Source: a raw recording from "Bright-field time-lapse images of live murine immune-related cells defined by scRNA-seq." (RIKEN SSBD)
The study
The depositors filmed single live mouse cells in bright field (Nikon Ti2-E, 20x objective), isolated each with an automated cell picker, and assigned its type by single-cell RNA sequencing. One set covers three cell lines (T cell, leukemia, hematopoietic progenitor); the other covers primary peripheral blood mononuclear cells (CD4+ T, CD8+ T and B cells).

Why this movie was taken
It is one of many recordings in a collection that pairs label-free movies with sequencing-defined cell types, and was not chosen for any event. It follows one primary CD4+ T cell. No treatment or stimulus is recorded; medium, temperature and substrate are unknown. There is no reporter: grey level is optical contrast and depends on focus. One focal plane, 30 frames, 1 min apart, 0 to 29 min. The field is a 32 x 32 µm crop, enlarged 4x (bicubic) to 0.08 µm per pixel, so fine detail is limited by the original 0.32 µm pixels. Contrast is fixed; no frames were dropped or averaged. The crop appears to be re-centred on the cell (inferred), so travel across the dish cannot be read. Any other cell in view is of unknown type.

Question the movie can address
What do the outline, size, internal texture and surroundings of this cell look like over 29 min, and do they change?

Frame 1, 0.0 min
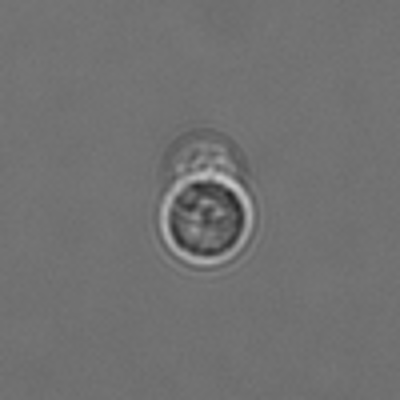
This is a single primary mouse CD4+ T cell, identified by sequencing after filming. In a resting circulating T cell, the nucleus fills most of the volume, leaving a thin rim of cytoplasm with mitochondria and other organelles. A cortex of actin and myosin beneath the membrane holds the cell round. Local actin growth can push out a protrusion, while a weakened or detached cortex lets pressure inflate a bleb. With no recorded stimulus or reporter, the movie asks only whether shape, size and texture hold over 29 min.

The main body is compact and almost perfectly circular, about 6–7 µm across, as expected for a small, unactivated lymphocyte under even cortical tension. Its mottled interior probably reflects mostly chromatin and overlying organelles, which bright field cannot separate.

The cell is not symmetrical, however. On one side lies a low-contrast dome, about 3–4 µm deep and nearly as wide as the body, with granular material near its base and a smoother outer zone. The low contrast suggests thin or dilute contents. It could be a bleb holding some cytoplasm, a flattened protrusion, or a remnant of another cell stuck to this one. A single frame establishes neither its continuity with the cell nor the cell's viability; its later behaviour may help separate these.

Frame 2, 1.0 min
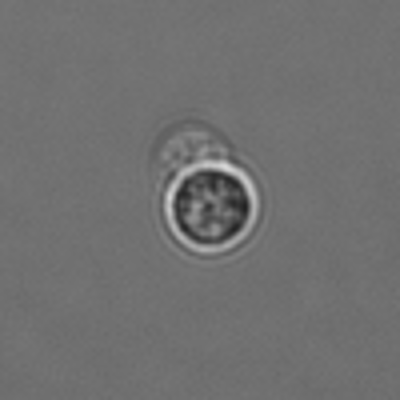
The cell keeps its round body and its dome, but the dome's attachment has shifted around the body by nearly 20°, with little change in its reach. The body stays circular and about the same size, which suggests that its cortical tension is still evenly balanced and that the dome is not noticeably growing at its expense.

A whole-cell roll, the dome sliding over the surface, or the body turning against a substrate-bound dome could all produce the shift. The body's mottling has changed without following a simple in-plane turn, so tumbling, organelle movement or a focus change may contribute.

Granules within the dome have also rearranged and now look more spread out, while its smooth outer margin remains. This could be cytoplasmic movement or passive tilting. In other cells, a typical bleb retracts over 1–2 minutes [PMC4632591], so persistence over one interval only weakly disfavours that reading. Continuity with the cell remains unproven.

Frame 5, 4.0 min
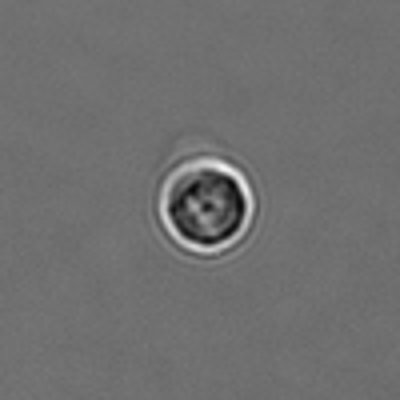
The cell's dome is fading and shortening, either because the cell is drawing it in or because it is rolling out of side view. Its rim was already fainter by 2 min at full reach, about 3.5 µm beyond the body. By 3 min it reaches a little under 3 µm. By 4 min it reaches no less, but is narrower and fainter still, with no resolvable granules. In blebs of other cells, actin and myosin reassemble under the membrane and draw the contents back over 1–2 minutes [PMC4632591], so retraction is plausible. Retraction alone should shorten a dome as it disappears, though, so the last fading also suggests thinning or tilting out of focus.

The attachment site does not hold still. It swings back by nearly 20° between 2 and 3 min, then part of the way forward again. That to-and-fro motion looks more like a loosely held cell rocking than a protrusion steadily moving around the cortex.

The body keeps its size, which does not exclude retraction: a thin dome's volume would barely widen it. A new pale crescent lies just inside the margin on the dome side, where the mottled interior has pulled back from the edge. It could be returned cytoplasm displacing the nucleus, or the dome now overlapping the body after a roll. Reappearance of the same granular dome would favour rolling.

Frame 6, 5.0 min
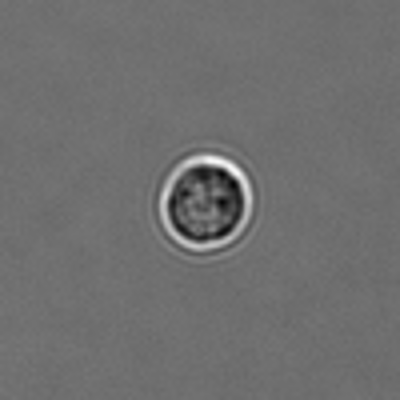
The cell has lost its last visible dome: the faint cap present at 4 min is gone, and an unbroken round margin now closes over that site. The loss over roughly three minutes fits a bleb or thin protrusion drawn back by cortical actin and myosin. A dome rolled above or below the body would also vanish from the outline, and this is a serious alternative: a free sphere of this size in watery medium would turn roughly 40–50° a minute by Brownian motion alone. Retraction, rolling and detachment of a stuck remnant all remain open, although no detached body is visible nearby.

The pale crescent inside the margin has also disappeared, and mottled material again reaches the edge there. If the crescent was returned cytoplasm, it has since spread around the nucleus; if it was the overlapping dome, that has retracted or moved further round. The central dark spot has given way to several off-centre ones, so the contents have shifted, the cell has turned, or focus has changed. The body is now slightly oval, about 6% longer than wide, but its area is essentially unchanged, with no sign of swelling or shrinkage.

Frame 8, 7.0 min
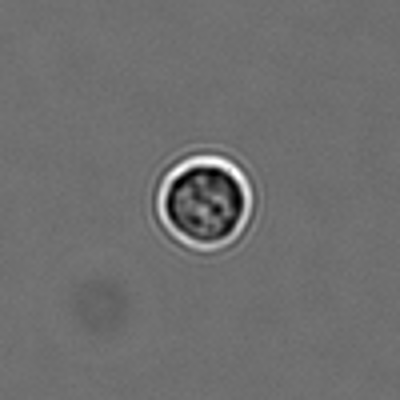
The cell stays rounded, with no dome at 6 or 7 min. Two more minutes of an unbroken margin mean the loss is not a one-frame lapse. The granular dome has not returned to the outline, which modestly favours retraction over continued rolling, though a dome hidden above or below the body remains possible. Body size is essentially unchanged, so the cell shows no gross volume change.

The interior keeps rearranging: dark patches on one side at 6 min give way by 7 min to separate dark foci around a paler centre. Tumbling or moving organelles could do this, as could a slight focus shift, which the darker inner margin at 7 min hints at.

A faint, blurred body about 4–5 µm wide enters at 6 min and is roughly 12 µm from the cell, centre to centre, at 7 min. It may be out-of-focus debris or another cell, or a stationary spot that the re-centred crop sweeps past as the T cell moves or drifts. It does not touch the cell and arrives from a distance, so it is unlikely to be the lost dome.

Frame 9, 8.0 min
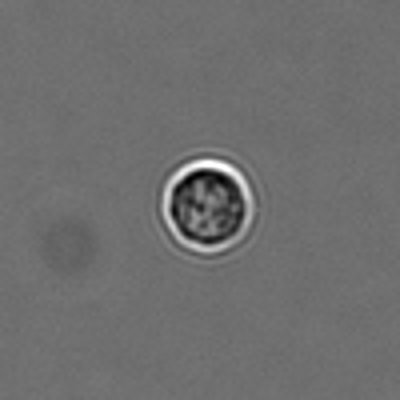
The T cell remains round and unpolarized, with no dome for a fourth consecutive frame, so its cortex still appears evenly tensioned. The continued absence mildly strengthens the case for retraction over rolling. The outline is at most a few percent narrower, too little to separate true shrinkage from a slight focus change.

Its interior has reorganized again: the two strongest dark foci at 7 min are replaced by an off-centre pair and finer mottling. No single in-plane turn clearly maps one pattern onto the other, so tumbling, organelle movement or focus remain possible.

The blurred body has shifted about 6 µm relative to the cell, but stays about 12 µm away, passing beside it without approaching. Crawling T cells can cover that distance in a minute, but typically with a leading edge and trailing uropod. This cell shows neither, so passive drift of one or both is more likely.

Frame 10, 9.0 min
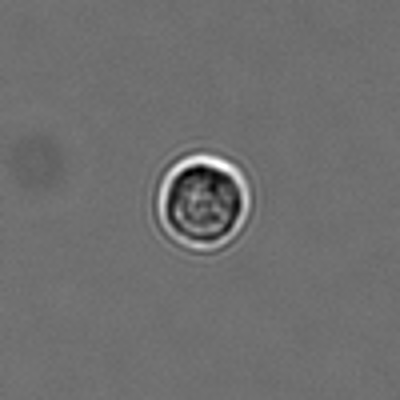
The T cell's cortex shows at most a faint, local unevenness. The margin flattens slightly along one arc and forms a blunt corner beside it, but the overall departure from a circle is no larger than at 5–6 min, when the cell was slightly oval. A local rise in actin-myosin tension could flatten the membrane, or a weakening beside it could let the corner bulge, and a dome tilted partly out of view could also alter the edge. The deviation is only about one original pixel or less, so it needs to persist before it counts as a shape change. No protrusion has emerged, and overall size is essentially unchanged.

Inside, the off-centre dark pair has given way to concentric mottling and one strong focus near the flattened arc. An organelle or a fold in the nucleus could lie there, but tumbling or focus could produce the same pattern.

The blurred body has moved another 6–7 µm relative to the cell and is now about 13–14 µm away. With the T cell still lacking a leading edge or uropod, passive drift remains the better explanation.

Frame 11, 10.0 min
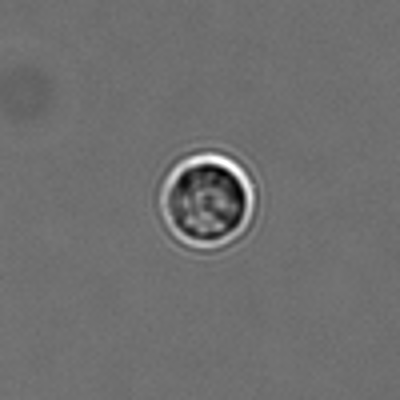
The T cell is round again, so its cortex shows no lasting imbalance. The flattened arc and blunt corner have gone, and the margin curves smoothly where they lay, with body size essentially unchanged. The hint of uneven tension at 9 min therefore did not persist: it was either a brief cortical fluctuation that relaxed within a minute, or a small tilt or focus effect. The dome is still absent and no protrusion has replaced it; a tiny speck on the outer margin is too small to interpret.

The strong dark focus beside that arc is also gone. Dark material now lies against another part of the margin, with pale granules at the far end of the cell. Tumbling or organelle movement could produce this, but the roughly concentric centre may be partly optical.

The blurred body has moved another 5–6 µm relative to the cell and is now about 17 µm away. The T cell remains unpolarized, so passive drift still fits better than crawling.

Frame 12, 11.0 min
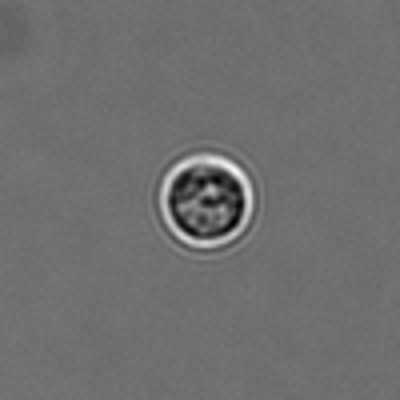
The T cell holds its round, resting-like form, so cortical tension still looks even. The margin stays smooth and circular at the same size, the flattening seen at 9 min has not recurred, and neither the dome nor a new protrusion appears. The tiny speck on the outer margin has gone and was not the start of an outgrowth.

Inside, the contents have largely been redrawn. Pale granular material again lies at the same end of the cell, while a short dark bar and an adjacent pale patch replace the concentric centre. Overall, the pattern matches that of 10 min no better than frames several minutes apart match each other, so neither a small tilt nor a large tumble can be singled out. Organelle movement and focus are also possible.

The blurred body has moved roughly another 5 µm relative to the cell and is now about 20 µm away, partly out of view. Similar steps over several minutes, with the T cell unpolarized, continue to fit passive drift.

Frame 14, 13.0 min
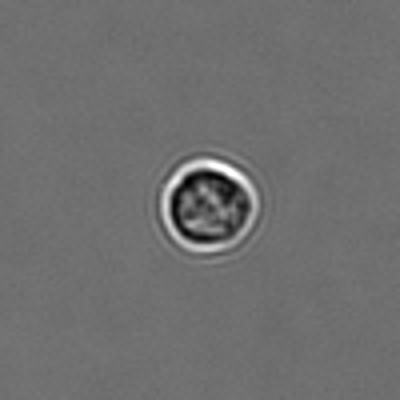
The T cell's cortex is losing its even balance again, this time for two consecutive frames. The circular margin at 11 min becomes faintly polygonal by 12 min, with short flattened arcs. By 13 min one longer arc has flattened and the adjoining side bulges into a blunt corner, making the cell slightly wider along that axis. The 9 min asymmetry therefore looks less like an isolated optical lapse. Because the flattened site moves between frames, shifting cortical actin-myosin tension or a weakly bulging patch is plausible, though a non-spherical cell that is tumbling would also change its outline. The bulge is still only a pixel or two deep, and is neither a bleb nor a leading edge.

Inside, a strong central dark focus with a pale ring appears at 12 min and is gone by 13 min, replaced by pale streaks. Its concentric form suggests focus or tilt contributes, so it need not be a real structure. The body shows no clear volume change, and the blurred neighbour has left view without contact.

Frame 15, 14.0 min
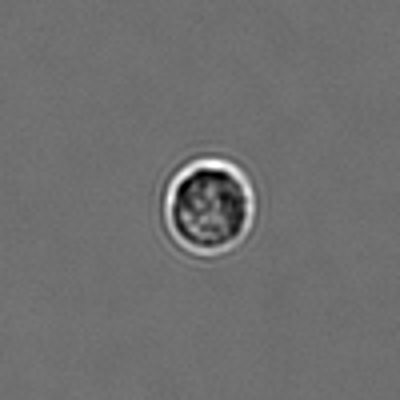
The T cell's blunt bulge has relaxed, leaving a smoother, slightly oval outline. The corner and the long flattened arc seen at 13 min are gone, and the cell is now about 10% longer along an axis roughly perpendicular to the one it was wider on. The cortex therefore seems to deform slightly and recover within a minute or two, with no deformation yet growing into a bleb or leading edge. Shifting actin-myosin tension would explain this, but so would a slightly non-spherical cell turning to show another profile. The projected area is perhaps a few percent smaller, too little to show volume loss.

The contents keep some continuity: pale material stays toward the same end, broken from streaks into patches around a short dark bar, and a dark zone persists on one flank, shifted slightly along it. That suggests a modest turn or local organelle movement rather than a large tumble, though a slight focus change could contribute. The dome remains absent.

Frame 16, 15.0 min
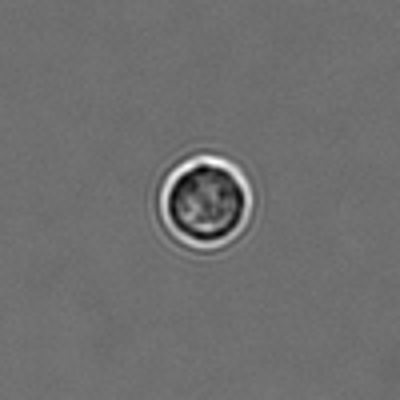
The T cell has eased from its slight oval back to a nearly circular form, but its cortex now shows a small, blunt point at the end opposite the pale material. Length and width again agree to within a few percent, so the 14 min elongation was another brief deformation or a changed view of a turning cell. The point is only about one original pixel high. It could be a locally weakened patch, a small actin-driven push or a surface fold, and must persist before it counts as a starting protrusion. Overall size is essentially unchanged and the dome is still absent.

The contents look partly conserved. Pale material remains at the same end, now partly as a crescent along the inner margin, while the dark flank has thinned to one distinct focus and the short dark bar has faded. Because the dark inner rim is also thicker and more even all round, a focus change probably explains some of this, so it is weak evidence for organelle movement.

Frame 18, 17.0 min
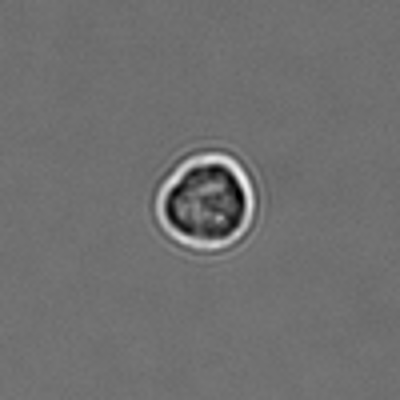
The T cell's cortex is now deforming more strongly than at any time since the dome disappeared. The small point at 15 min does not persist: by 16 min that end is broadly rounded and an adjoining arc has flattened. By 17 min the cell is a rounded triangle, with a flattened flank still on that side and a new, shallow inward curve on the other, between two blunt lobes.

A shape that is merely oval cannot show an inward curve just by turning, so real deformation is more likely than at 13–14 min, unless a dent has rotated into view. Local actin-myosin contraction could pull the margin in, or pressure could bulge softer cortex on either side. The lobes have the body's own contrast, so they do not look like the pale dome returning. They are too blunt to call a leading edge and uropod.

The projected area is similar or slightly larger. A central dark focus at 16 min gives way to an oblique pale band and a bright granule, through organelle movement, turning or focus.

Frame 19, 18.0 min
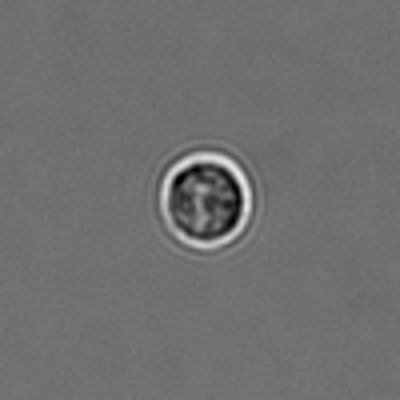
The T cell's cortex has recovered from its strongest deformation so far within a minute. The inward curve has filled out and its two flanking lobes have merged into a smooth, nearly round margin, with only slight flattening near the old dent. The cell is about 5–8% longer than wide, and its projected area is similar or slightly smaller, so there is no clear volume change. Local actin-myosin contraction that then relaxed would fit, as would softer bulges being drawn back; a dent turning out of view remains possible. Either way, the deformation did not develop into a leading edge and uropod, and the pale dome has not returned.

Inside, the oblique pale band and bright granule have given way to a branching pale band running lengthwise. The dark zone along one flank persists, and a compact dark patch lies under the flattened arc. This partial continuity is compatible with contents shifting as the cell rounds, though turning or focus could contribute.

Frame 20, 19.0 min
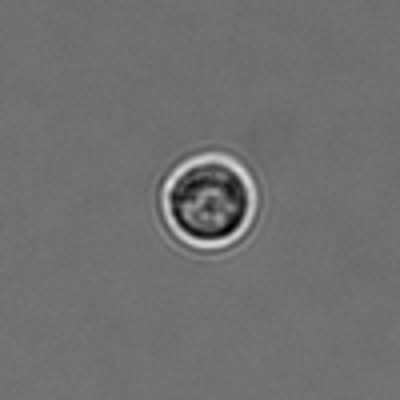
The T cell's cortex has evened out again while its contents now look divided into two zones. The slight elongation at 18 min has nearly gone: the cell is only about 2–3% longer than wide. A shallow flattening can still be made out, but the outline as a whole departs from a circle no more than in its roundest frames, so it is not good evidence of uneven tension. No protrusion has emerged, and the projected area is essentially unchanged.

The lengthwise pale band has been replaced by a dark arc roughly 1.5–2 µm inside the margin, separating a thin, finely granular cap from a rounded, mottled region. The nucleus may have shifted to the far side, leaving cytoplasm and organelles in the cap. The arc could instead mark a nuclear fold or the old dome overlapping the body. Such a complete change within a minute also fits tumbling or refocusing, so the arc must persist before it counts as a boundary.

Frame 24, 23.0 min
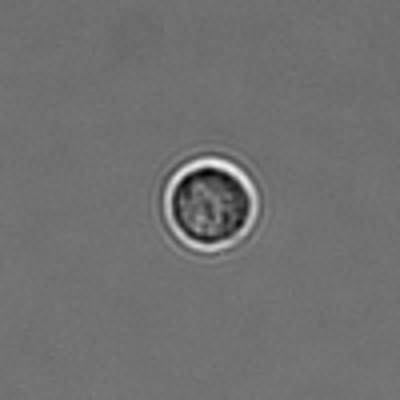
The T cell's cortex deforms briefly and recovers on the side that held the granular cap. At 20 min the outline is as round as at any time, with at most a small notch on its inner edge. At 21 min a shoulder beside the cap flattens and the cell becomes about 7–8% longer than wide. At 22 min a flat arc lies over the cap itself, and by 23 min the margin is nearly round. Local actin-myosin contraction or a softer patch there would fit, but two deformed frames cannot exclude a slightly faceted cell turning. No protrusion grows, and size is essentially unchanged.

The dark material keeps its side for longer than the arc keeps its shape. At 20 and 21 min, dark foci lie along roughly the arc's line. At 22 min a dark patch still occupies that side, under the flattened arc, with a pale transverse band beside it. A structure present for four frames is unlikely to be a one-frame optical effect. By 23 min it has given way to fine, low-contrast mottling, so a lasting boundary between nucleus and cytoplasm is unproven. Organelles may be shifting around the nucleus, or focus or tilt may have changed.

A very faint, blurred shade lies just outside the cell at 20–22 min, about 7–8 µm from its centre, and has left its side by 23 min. It is probably something far out of focus, and nothing shows contact.

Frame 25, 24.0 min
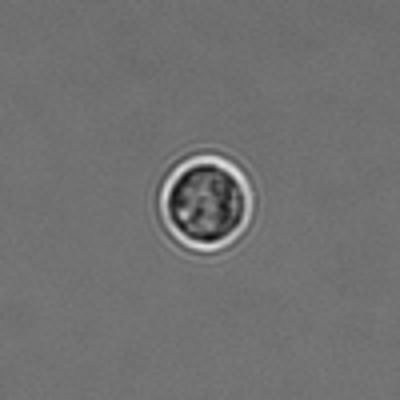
The T cell's cortex stays close to evenly tensioned while its contents regain a two-zone look. The margin is smooth and nearly round, at most about 5% longer than wide, with no flattening beyond that of its roundest frames. Projected area is essentially unchanged, and neither a protrusion nor the pale dome appears.

Inside, the fine mottling of 23 min gives way to a broken dark arc about 1.5 µm inside the margin, with a thin pale strip outside it. It resembles the 19 min arc but does not lie on the same side: it sits roughly a quarter-turn around the cell. If both mark the edge of an off-centre nucleus bordered by organelles, either the nucleus has shifted within the cell or the whole cell has turned. Otherwise they are two different structures, such as separate organelle clusters or nuclear folds. The likeness therefore does not yet show a lasting boundary. A bright granule near the opposite margin could be a vesicle or lipid droplet, but it has no clear counterpart at 23 min, so its movement cannot be traced.

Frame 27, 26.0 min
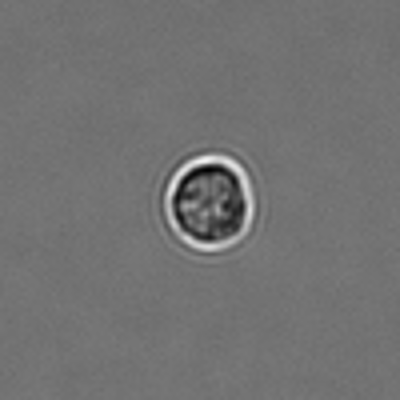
The T cell's cortex deforms again, more strongly than at any time since 17 min. At 25 min the margin is still smooth and nearly round, but by 26 min a long arc has flattened, faintly indented, with a blunt corner at each end, leaving the cell about 10% longer than wide. This arc lies some 40–70° around the cell from the sites flattened at 21–22 min, so it is a neighbouring or shifted site rather than a repeat at one spot. Local actin-myosin contraction at changing sites would fit, as would one softer patch carried round as the cell turns. The projected area is essentially unchanged, and no protrusion or dome appears.

Inside, the broken dark arc reduces to one strong focus at 25 min, which stays near the same flank at 26 min. The pale strip outside it shrinks to a patch, then gives way to darker material beneath the flattened arc. Organelles there may have been displaced as the margin flattened, or a tilt may have hidden the strip. The focus looks more durable than the arc, so an actual nucleus–cytoplasm boundary remains unproven.

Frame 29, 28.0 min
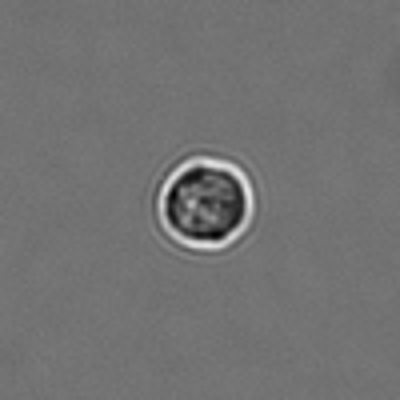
The T cell's cortex evens out, then deforms at two sites at once. By 27 min the long flattened arc has rounded up within a minute. By 28 min, two blunt corners stand on roughly opposite parts of the margin, each beside a flat or faintly indented stretch, with the side that was flat at 26 min now curving outward between them. Local actin-myosin contraction at both notches could produce this, or pressure could push out softer cortex between them. Inward curves are hard to explain by turning a simple oval, although an existing dent could have rotated into view. The projected area is about 6% larger than at 27 min but within the movie's range, with no pale dome or leading edge.

At 27 min a dark arc with an outer granular strip returns, at a position between those of 19 and 24 min. A similar pattern seen at three places around the cell could be the edge of one off-centre nucleus in a turning cell, or different organelle groups. By 28 min the arc is gone, and dark material lies under the corners instead; shifting contents, turning or focus could explain that, so a stable boundary remains unproven.

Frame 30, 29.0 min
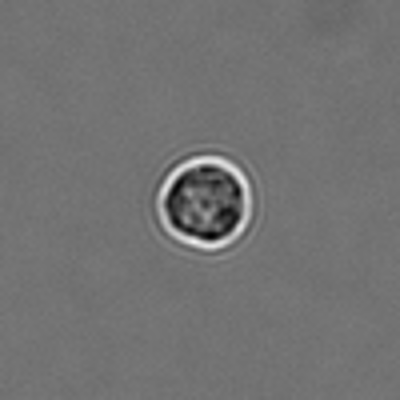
The T cell's cortex relaxes at one of its two deformed sites and shifts at the other. The corner and notch at one end have filled out into a smooth curve, while the opposite end keeps a blunt corner, now with a shallow dent on its other side and a further blunt corner beyond it. Local actin-myosin contraction moving around the cortex would fit, but so would a bulge sliding past or a slight roll. Projected area is essentially unchanged, with no dome or leading edge.

Dark material still lies under the remaining corner, and the central dark focus may have a counterpart, so some contents may be conserved. A new dark loop near one flank could be organelles or a nuclear fold, but one frame cannot tell, and turning or focus could also produce it. A blurred body about 17–18 µm away lies at the edge of view, without contact.

Across 29 min, the cell loses its dome once, holds its size and repeatedly makes small, reversible deformations without lasting polarity. This suggests a resting lymphocyte with an active cortex, though without a reporter, passive turning is not excluded and neither activity nor viability is proven.

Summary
A resting circulating CD4+ T cell is mostly nucleus with a thin rim of cytoplasm, held round by an actin-myosin cortex; blebs or protrusions form where that cortex weakens or actin grows. This primary cell began as a round body about 6–7 µm across, with a pale, granular dome 3–4 µm deep. The dome rocked to and fro around the body by up to 20°, shortened to a little under 3 µm by 3 min, faded further without shortening at 4 min, and was absent from the outline from 5 min. Cortical retraction is plausible, but rolling out of side view, or loss of a stuck remnant, remains possible.

The outline then stayed mostly round, slightly oval at 5 min. From 12 min it repeatedly flattened or dented and usually recovered within a minute or two, most strongly at 17, 26 and 28 min. No leading edge or uropod formed. Interior texture rearranged almost every minute, while projected area held within about 4% of its mean. This fits a resting lymphocyte with an active cortex, but neither cortical activity nor viability is proven.

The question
The movie answers this partly. Outline changes are clear: the dome is present at 0–2 min and gone by 5 min, and small, mostly reversible deformations appear at 13, 17, 22, 26 and 28–29 min. Projected size shows no clear change (compare 0, 8, 19 and 29 min), although one plane cannot measure volume. Internal texture changes throughout, but the movie cannot separate organelle movement from tumbling or focus. The surroundings hold only blurred bodies. One passes at 6–11 min, coming no closer than about 11–12 µm, centre to centre; a much fainter shade lies about 7–9 µm away at 16–22 min; others show at the edge of view at 0 and 28–29 min. None visibly touches the cell. Because the crop is probably re-centred, the movie cannot tell which of them moved.

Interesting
1. The dome's disappearance (2–5 min) could be retraction of a bleb or thin protrusion. Confidence is low to moderate: the granular dome never returned, as a freely tumbling one should have, but its rocking and its final fading without shortening suggest turning or tilting. Another CD4+ T cell in the collection shows pale crescents that change position within minutes, so such domes are not unique to this cell. Membrane and F-actin labels with fast z-stacks would distinguish retraction from rolling; blebbistatin would test whether retraction needs myosin.

2. Deformations recurred at changing sites: 13, 17, 21–22 and 26 min, then two at once at 28 min. They could reflect local actin-myosin contraction or a softer patch. Confidence is low to moderate, since an unattached cell of this size should turn by tens of degrees a minute; the inward curves at 17 and 28 min are the best evidence for real deformation. Imaging labelled myosin alongside a surface-bound bead would separate contraction from rotation.

3. A dark arc inside the margin appeared at 19, 24 and 27 min, but at different positions: the 24 min arc lay about a quarter-turn from the first, and the 27 min arc between them. Dark material stayed on the first side through 22 min. It could mark the edge of an off-centre nucleus in a turning cell, or different organelle groups. Confidence is low, because it faded repeatedly and focus affects contrast. Live DNA and mitochondrial dyes in z-stacks would test this.

